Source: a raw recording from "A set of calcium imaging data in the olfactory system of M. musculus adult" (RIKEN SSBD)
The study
In vivo two-photon GCaMP imaging of the adult mouse olfactory system (sensory neuron cell bodies, their axon terminals in glomeruli, and mitral/tufted cells), comparing activity during nasal airflow and during odors.

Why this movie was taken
It is one trial of many in a series on mechanosensory (airflow) responses, not chosen for what it shows. It films olfactory sensory neuron cell bodies in the olfactory epithelium of a living mouse (GCaMP variant not recorded). Site and an unnamed odor are inferred from the folder name 'OE_odor'. Artificial sniffing, one cycle per 0.6 s, is also inferred. Stimulus times are not recorded; odor onset at about 49 s is an estimate for the series. Both panels show the same 509 x 24 µm strip, 0.66 µm per pixel as displayed. Top: fluorescence (gray, gamma 0.8, lightly smoothed). Bottom: dF/F against the mean of 42-47 s, 3 µm blur, detector offset not subtracted: black no change, red +18%, yellow +48%, white +90% or more, blue -15%, cyan -30%. 282 frames, 0.106 s apart, each the mean of 3 scans, covering 30.0-59.8 s of a 60 s recording. No motion or bleaching correction; airflow may move the tissue.

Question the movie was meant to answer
Does calcium in these cell bodies change during artificial sniffing or the probable odor period, and if so when and in which cells?

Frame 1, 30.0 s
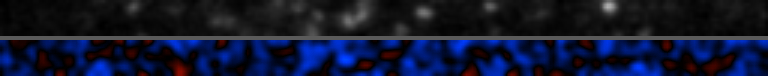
Olfactory sensory neurons pack the nasal epithelium as bipolar cells, each with a dendrite ending in cilia in the mucus and an axon running to a glomerulus in the olfactory bulb. Each mature neuron generally expresses one odorant receptor type. In other work, receptor binding activates Golf and adenylyl cyclase III, and the resulting cAMP opens cyclic-nucleotide-gated channels. Calcium-activated chloride channels amplify the depolarization, and spikes open voltage-gated calcium channels in the soma, which GCaMP reports. Some of these neurons also respond to airflow pressure through the same cAMP cascade, so the trial asks which cell bodies follow the sniffs alone and which need odor.

At this moment the neurons are probably near rest, well before the estimated odor time. A handful of roughly 10 µm somata stand out from dim neighbours, which could mean higher resting calcium, more indicator or better focus; brightness alone does not show that they are firing. The whole strip sits modestly below its own 42-47 s level, and the brightest soma, the central pair, the oval soma and the broad dim cell are all about 5-10% low. Neurons with different receptors would hardly share one calcium deficit, so weaker illumination or detection is a likelier reason than lower calcium. The fine mottling is largely noise. One frame cannot reveal sniff locking.

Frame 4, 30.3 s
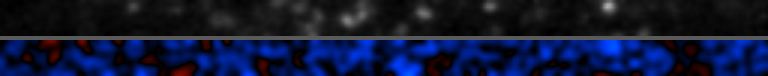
The neurons stay quiet over these 0.3 s: no soma brightens or dims beyond the flicker between neighbouring frames. The small patches above reference appear and vanish within about 0.1 s at unrelated places. Somatic GCaMP usually takes several hundred milliseconds to decay, so these are more likely photon noise in dim tissue than calcium transients. The interval spans only about half of the inferred 0.6 s sniff cycle, so it cannot rule out weak sniff-locked responses.

The brightest isolated soma stays below its own 42-47 s level throughout, by roughly 10-15%. It is not special in this: the central pair lies about 5-10% low, and the oval and broad dim somata a little less, so the deficit is shared across cells. A shared loss of this kind is expected if the whole strip is lit or detected slightly less well, and gives no reason to infer lower resting calcium in any one neuron. The somata hold their positions, so no sideways displacement accounts for it.

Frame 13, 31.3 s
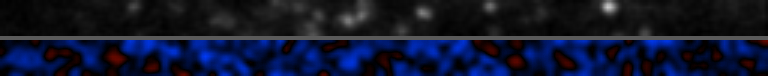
The olfactory sensory neurons remain quiet, with no soma making a sustained rise or fall over this second. The tissue does appear to be moving with the inferred 0.6 s sniff: the strip brightens faintly, by about 1%, near 30.6 and again near 31.2-31.3 s. Air is therefore probably already flowing. The neurons show no added calcium rise on top of this wobble, although GCaMP's slow decay could blur repeated small responses into a raised baseline.

The brightest isolated soma dips further below its 42-47 s level at 31.0 s and comes close to it at 31.3 s, half a sniff later. Another bright soma, between it and the oval cell, makes the same swing at the same times. Calcium would not usually leave and re-enter a soma so quickly, so the paired swing fits cells sliding slightly in and out of focus with each sniff. The equally brief dip beside the central oval soma lies off-centre on the cell, again as a small movement would produce.

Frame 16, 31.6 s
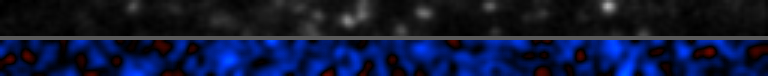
The olfactory sensory neurons stay quiet, and no soma starts a calcium transient in these 0.3 s. The brightest isolated soma is below its 42-47 s level again at 31.4 s and remains there through 31.6 s, which is half a sniff after its approach at 31.3 s. That approach was therefore a crest of the sniff-linked wobble rather than the start of a rise. One cell of the central pair also stays below reference throughout.

Because these bright cells give the most reliable signal, their repeated deficit is unlikely to be photon noise alone. The oval soma and dimmer cells are also low, which favours a shared imaging cause over lower calcium in particular neurons. Elsewhere, patches above and below reference rearrange from frame to frame in dim tissue without following any cell, so they give no evidence of firing. The interval covers only half an inferred sniff cycle and cannot by itself test for sniff locking.

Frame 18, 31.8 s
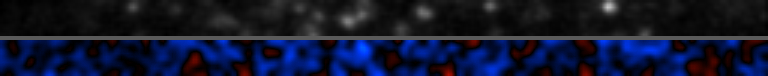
The olfactory sensory neurons remain quiet over these 0.2 s, with no soma starting a rise that outlasts the frame-to-frame flicker. The brightest isolated soma is clearly below its 42-47 s level at 31.6 and 31.7 s, then appears closer to it at 31.8 s. It made the same approach at 31.3 s, close to one inferred sniff earlier, so this is probably the next swing of the sniff-linked wobble and not calcium entry. The upper cell of the central pair goes the other way, dipping to about 15% below reference at 31.8 s. Opposite swings at the same moment are what a small tissue movement would cause, as one cell comes into focus while another leaves it. Airflow-driven calcium in neurons with different receptors could differ in size, but would not readily reverse sign.

More patches sit above reference at 31.8 s, but most lie in dim tissue and do not persist from the preceding frame, so they do not identify active neurons.

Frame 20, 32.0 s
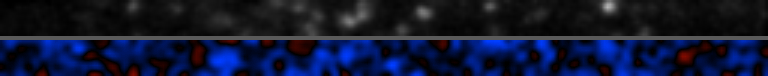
The olfactory sensory neurons stay quiet, and no soma starts a sustained calcium rise in these 0.2 s. The brightest isolated soma drops clearly below its 42-47 s level again by 32.0 s, so its approach at 31.8 s was another sniff-spaced swing, like the one at 31.3 s. In the central pair, the upper cell's deeper dip at 31.8 s eases at once as the brightest soma falls, while the lower cell is now the one further below reference, at 31.9 and 32.0 s. A swing that passes between touching cells within about 0.1 s fits noise or slight tissue movement better than calcium clearance, which is usually slower in a soma.

A dim, broad soma to one side of the pair also looks lower at 32.0 s, but one frame in a weak cell does not show inhibition. The modest deficit across the strip continues in bright and dim cells alike, which favours a common illumination or detection cause over a calcium difference.

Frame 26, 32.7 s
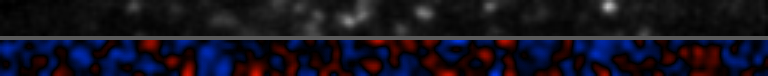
The neurons show no cell-specific calcium transient in this interval, which spans about one inferred sniff cycle. The brightest isolated soma is deepest below its 42-47 s level at 32.1-32.3 s, then eases toward it. The oval soma beside the central pair dips at 32.1-32.2 s and recovers in step, as expected if each sniff shifts these cells slightly out of focus rather than inhibiting them.

At 32.7 s the strip steps up together, within about 0.1 s. Independent photon noise would not shift so many places in one direction. The somata take part: the oval soma and both cells of the central pair rise by roughly 4-7% of their reference level, and dim tissue between cells rises too. A jump this fast, shared by cells that should carry different receptors and by the tissue between them, fits a change in illumination or detection better than simultaneous firing. If airflow had driven calcium into many neurons at once, their responses should have differed in size and built up over several frames.

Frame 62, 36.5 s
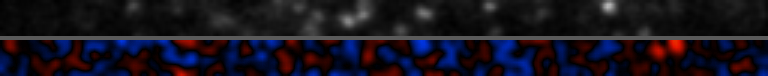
The neurons remain mostly quiet over these 3.8 s, and no bright soma makes a sustained calcium response. The strip-wide step that began at 32.7 s completes by about 33.1 s and holds. Every soma and the tissue between them ends about 10% brighter by nearly the same factor, with no change in cell position or sharpness. Calcium entry would favour some neurons over others, and a focus shift would blur or sharpen them, so the common factor points to illumination or detection. Three other trials of the same field show no such lasting step at this time, so it is not a scheduled airflow response.

The brightest isolated soma now averages within about 2% of its 42-47 s level, so its earlier deficit belonged to the shared step. The upper cell of the central pair also stays within flicker of reference.

A dim area just beyond the brightest soma has a patch above reference at 35.8 s and a stronger one at 36.5 s, but each fades within a few tenths of a second. That is too brief for a usual somatic GCaMP transient and is probably noise in weak tissue. After the step, the brightest and oval somata sway by about 3-4% at the 0.6 s sniff period, which fits tissue movement with airflow.

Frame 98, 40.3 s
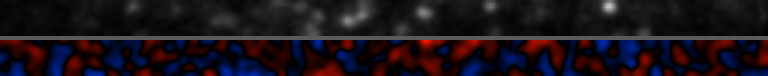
The olfactory sensory neurons show no cell-specific calcium response. There is no slow climb either: averaged over whole sniffs, the tissue between somata stays within about half a percent of its 42-47 s level. It looks lower at 37.1 s and higher at 38.4 s because those moments fall at different phases of a 0.6 s wobble of about 1%.

The wobble itself is the airflow signature. The brightest and oval somata swing by about 3-5% once per inferred sniff, while the upper cell of the central pair swings the opposite way. Half a cycle's opposition between cells fits small movement of the epithelium through the focal plane better than rhythmic calcium entry, although a weak calcium component could hide within it.

The brightest soma comes close to reference around 38.4-39.0 s and is slightly below it at 40.3 s, the lower cell of the pair dips at 39.0 s, and the oval soma sits slightly above reference at 39.7-40.3 s. These departures are no larger than the wobble and flicker. The candidate beyond the brightest soma leaves no lasting signal, so it gives no case for sustained firing.

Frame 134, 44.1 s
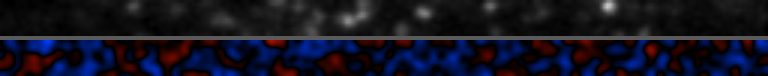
The olfactory sensory neurons remain near baseline, and no cell body makes a sustained calcium rise. From 42.2 s the frames fall within the reference window itself, so values near zero are expected by construction and do not show that activity has returned to rest. The brightest soma fluctuates around its reference level, with no drift that would suggest changing resting calcium.

The epithelium keeps moving with the inferred sniff. The brightest soma, the oval soma and a bright cell between them swing together by about 3-4% every 0.6 s, at the same point in the cycle as in three other trials of this field. At 44.1 s the tissue between cells is about 1% low, which is the trough of this cycle, and the oval soma and the central pair stay within about 2% of reference. So the apparent strip-wide drop is neither inhibition nor a new focus change. The rhythm shows that airflow is reaching the tissue, while its tiny displacements explain the swings without calcium entry.

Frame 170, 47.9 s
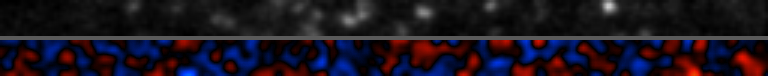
The olfactory sensory neurons stay near baseline as the estimated odor time approaches, and no cell body makes a clear calcium rise. The sniff-linked wobble continues: the brightest and oval somata swing by about 4% every 0.6 s, and the upper cell of the central pair swings oppositely. The brightest soma's dip at 46.0 s falls in the trough of that cycle, and it is otherwise near its reference level, with no trend toward activation.

At 47.9 s, just after the reference window ends, the oval soma and the dim tissue around it sit modestly above reference. The cell was at most slightly raised at 47.3 s, and the increase extends beyond its outline near a crest of the sniff cycle, so movement and noise are better explanations than early calcium entry. A stronger patch at the far end of the strip lies where no soma is resolved and was elsewhere at 47.3 s. Neither shows the build-up over several frames expected of firing. Over more than 15 s of visible sniff rhythm, airflow has produced movement but no lasting calcium response in any soma.

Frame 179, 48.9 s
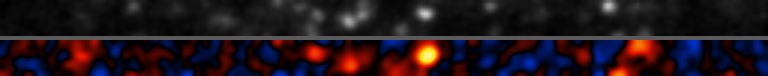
The oval soma beside the central pair is now taking up calcium, the first clear cell-specific response in this movie. Its GCaMP signal is near reference at 48.2 s, rises from about 48.4-48.5 s and climbs in every frame to well over 50% above reference by 48.9 s. The increase stays confined to the cell while most neighbours and the brightest soma show no comparable rise, so a shared focus or illumination change cannot explain it. The weak signal here at 47.9-48.0 s vanished first, so it was not this response starting.

By 48.9 s the lower cell of the pair, a small soma next to it, a dim cell far to that side and dim spots around the brightest soma also rise, more weakly, about 0.3-0.4 s behind the oval soma.

Odor is the likely driver: receptor-driven cAMP would depolarize selected neurons, and spikes would admit calcium to the soma. In three other trials of this field the same oval soma rises at the same time to within about 0.1 s, so chance spontaneous firing is ruled out and something timed by the trial drives it. Steady airflow alone is unlikely, since sniffing had run for many seconds without such a response.

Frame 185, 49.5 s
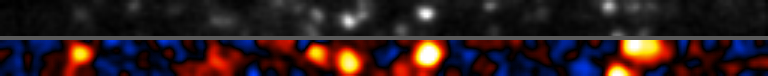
A sparse set of olfactory sensory neurons is now taking up calcium, so the response is no longer limited to one cell. The oval soma reaches roughly 90% or more above reference by about 49.2 s and stays there. The lower cell of the central pair, the small soma next to it, a dim cell far to that side, and at least two dim sources flanking the brightest soma rise over these 0.6 s and persist, confirming the weak rises at 48.9 s. A broad dim cell begins a weaker rise from about 49.1 s, and a faint soma beside the oval one joins it. The brightest soma and the pair's upper cell stay near reference, which argues against a shared focus or illumination change.

Near-simultaneous activation of scattered cells fits odor onset: neurons whose receptors bind the odor would depolarize and spike, while their neighbours stay silent. The sniff-linked wobble of the tissue does not grow at this time, so a stronger sniff is not an obvious alternative, though an unrecorded change in airflow cannot be excluded. The differing climbs could reflect receptor sensitivity, odor access or indicator level, and the same order recurs in three other trials, so they are stable properties of these cells or of how odor reaches them.

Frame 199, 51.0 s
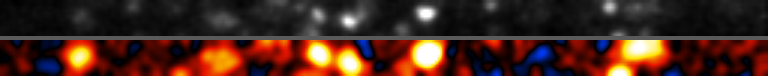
The responding olfactory sensory neurons keep accumulating calcium, and weaker, slower cells are joining them. The oval soma holds at 90% or more above reference. The lower cell of the central pair reaches that level by about 50.0 s and the small soma next to it by about 50.5 s, and the far dim cell climbs to 80% or more. A broad, dim source between that cell and the small soma builds from a faint rise to roughly 40-50%, the faint soma beside the oval one reaches about 30%, and a source at the strip's edge strengthens from about 50 s. The brightest soma and the pair's upper cell show no comparable rise, so recruitment remains selective.

Repeated odor sniffs probably sustain receptor-driven cAMP and firing, with slow cells perhaps less sensitive or reached by odor later. Slow GCaMP decay could also sum separate bursts, and the map's ceiling hides modulation in the strongest cells. The strip-wide lift at 51.0 s is only about 3% and includes dim tissue. A lift of 2-3% comes at the same moment in three other trials, so it is probably a trial-timed movement or airflow change rather than slow drift or widespread calcium entry.

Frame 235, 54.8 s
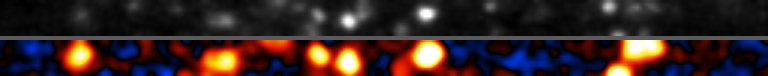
The responding olfactory sensory neurons pass their calcium peak in this interval, at about 51.5-53 s for most, and then begin to diverge. The oval soma holds its maximum, and the broad dim source climbs further to a plateau at its own maximum by about 54 s. The others already decline by 54.8 s: the sources flanking the initially brightest soma and the far dim cell keep roughly four fifths of their peak rise, the lower cell of the pair almost nine tenths, and the small soma and the faint soma beside the oval one about two thirds. The fall is partly hidden where a cell still exceeds the map's 90% ceiling. Non-responding somata stay near reference, so bleaching or drift is not the main cause.

Calcium-calmodulin feedback could desensitize the transduction channels, as known from other work (PMC7198493), or odor may already be weakening; its end is not recorded. Continued firing would explain why the oval and broad cells hold.

The sources flanking the brightest soma also flicker by roughly 6-10% at the sniff period. They do so at the same phase as the silent upper cell of the pair, so movement explains most of it and locking of calcium to the sniff remains unproven. The strip-wide lift of 51.0 s lasted only about 0.2 s.

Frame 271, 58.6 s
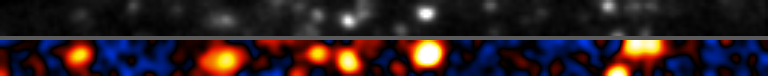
The odor-responsive neurons, if odor is the cause, are still active nearly 10 s after the first rise, but most are now losing calcium signal. The sources flanking the initially brightest soma look steady at the map's ceiling, yet by 58.6 s their underlying signal has fallen to roughly half of its peak rise. The far dim cell and the edge source also fall to about half, the lower cell of the pair to about two thirds, and the small soma and the faint soma beside the oval one to between a third and two fifths. Only the oval soma and the broad dim source keep more than 90% of their peak.

Non-responders and dim tissue change by no more than about 3%, so bleaching and focus drift cannot account for losses of this size. The decline takes several seconds, slower than somatic GCaMP usually decays, which suggests waning but continued firing or slow calcium clearance. Calcium-calmodulin desensitization of the transduction channels could explain it, as could falling odor concentration or the odor's end. Cell-to-cell differences recur in the same order in other trials of this field, so they belong to the cells or to their odor exposure. The sniff-period flicker persists at its earlier phase, still as movement would give.

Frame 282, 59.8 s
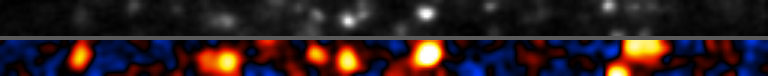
The responding olfactory sensory neurons still hold raised calcium as the movie ends, about 11 s after the first rise, so their return to baseline is never seen. The oval soma and the broad dim source remain near their maximum. The sources flanking the initially brightest soma and the far dim cell are down to about half of their peak rise, the lower cell of the pair to about 60%, and the small soma to about a third, all still slipping.

The responders do show a rhythm when followed through each sniff. The sources flanking the brightest soma brighten and dim together by about 7% every 0.6 s, and the oval soma swings by about 2% nearly opposite to them. The same opposition was present before any response, and the silent brightest soma and the pair's silent upper cell still show it. Airflow moving the tissue explains it best, and any calcium modulation by the sniff is smaller than this movement.

Overall, a sparse set of somata responds from about 48.4 s, while the brightest soma and the pair's upper cell stay near baseline. Odor acting on selected receptors fits best, because the same cells respond at the same time in three other trials and steady sniffing earlier evoked no such rise. Without a recorded stimulus time or no-odor control, a change in airflow cannot be excluded.

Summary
Olfactory sensory neurons turn receptor binding into cAMP, depolarization and spikes, and the resulting calcium entry brightens somatic GCaMP. Some also respond to airflow pressure through the same cascade, as other work shows. From 30 to 48 s no soma showed a lasting calcium response. The epithelium moved slightly with the 0.6 s sniff throughout. Between 32.6 and 33.1 s every cell and the tissue between brightened by about 10% by nearly the same factor, an illumination or detection step rather than calcium.

The oval soma began to rise at about 48.4 s and passed 90% by 49.2 s. From 48.7-49.1 s other scattered neurons joined: the lower cell of the central pair, a small soma, a far dim cell, sources flanking the initially brightest soma and, more slowly, a broad dim cell. Most peaked at 51.5-53 s, then declined. By 59 s the flanking sources and far dim cell were at about half of their peak rise and the small soma at a third, while the oval and broad cells stayed above about 90%. Non-responders changed by about 3% at most, so the declines are not bleaching.

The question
The movie answers partly. Calcium clearly changes in the probable odor period: roughly eight sources, plus a few weak ones, rise from 48.4 s and remain raised to the end, while the initially brightest soma and the pair's upper cell stay near baseline. Frames from 48.2 to 51.0 s show recruitment, and 49.5 and 59.8 s show the same sources persisting. Three other trials of the same field repeat the same cells, order and onset to within about 0.1 s for the fastest cell, which rules out spontaneous firing and shared focus changes.

For airflow, a 0.6 s rhythm of about 1% in the strip and 3-5% in some somata runs from 30 s to the end. Some cells brighten while others dim, the brightest soma brightens along one edge as it dims along the other, and the field sways by about 0.1 µm. This is mainly movement, so airflow reaches the tissue but no calcium response to it can be separated. A small one remains possible, since about half of glomeruli receive airflow-responsive axons in other preparations (PMC13116878). Without stimulus times or a no-odor trial, odor is likely but unproven.

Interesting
1. Resting brightness does not predict response: the initially brightest soma stays near baseline while dim sources beside it exceed the ceiling. It may lack a receptor for this odor, or have high calcium that nearly saturates its indicator. The contrast is clear, its cause is not. Forskolin, other odors and a calcium-insensitive marker would separate these.

2. Recruitment is staggered: the oval soma leads by 0.3-0.4 s and reaches half of its peak about 0.7 s after it starts, whereas the broad dim source needs 3 s or more to approach its maximum. The order repeats across trials, so I am confident of it, but receptor sensitivity, odor access or out-of-focus cells could cause it. A concentration series with measured odor delivery and z-stacks would test this.

3. Responders fade differently: the small soma loses two thirds of its rise and the flanking sources about half, while the oval and broad cells hold. The same ranking recurs in the other trials, so confidence in the difference is high, although the oval soma partly saturates the display. Cell-specific adaptation or odor clearance could explain it. Timed odor pulses of different lengths, and mice lacking calmodulin regulation of the transduction channel, would test it.

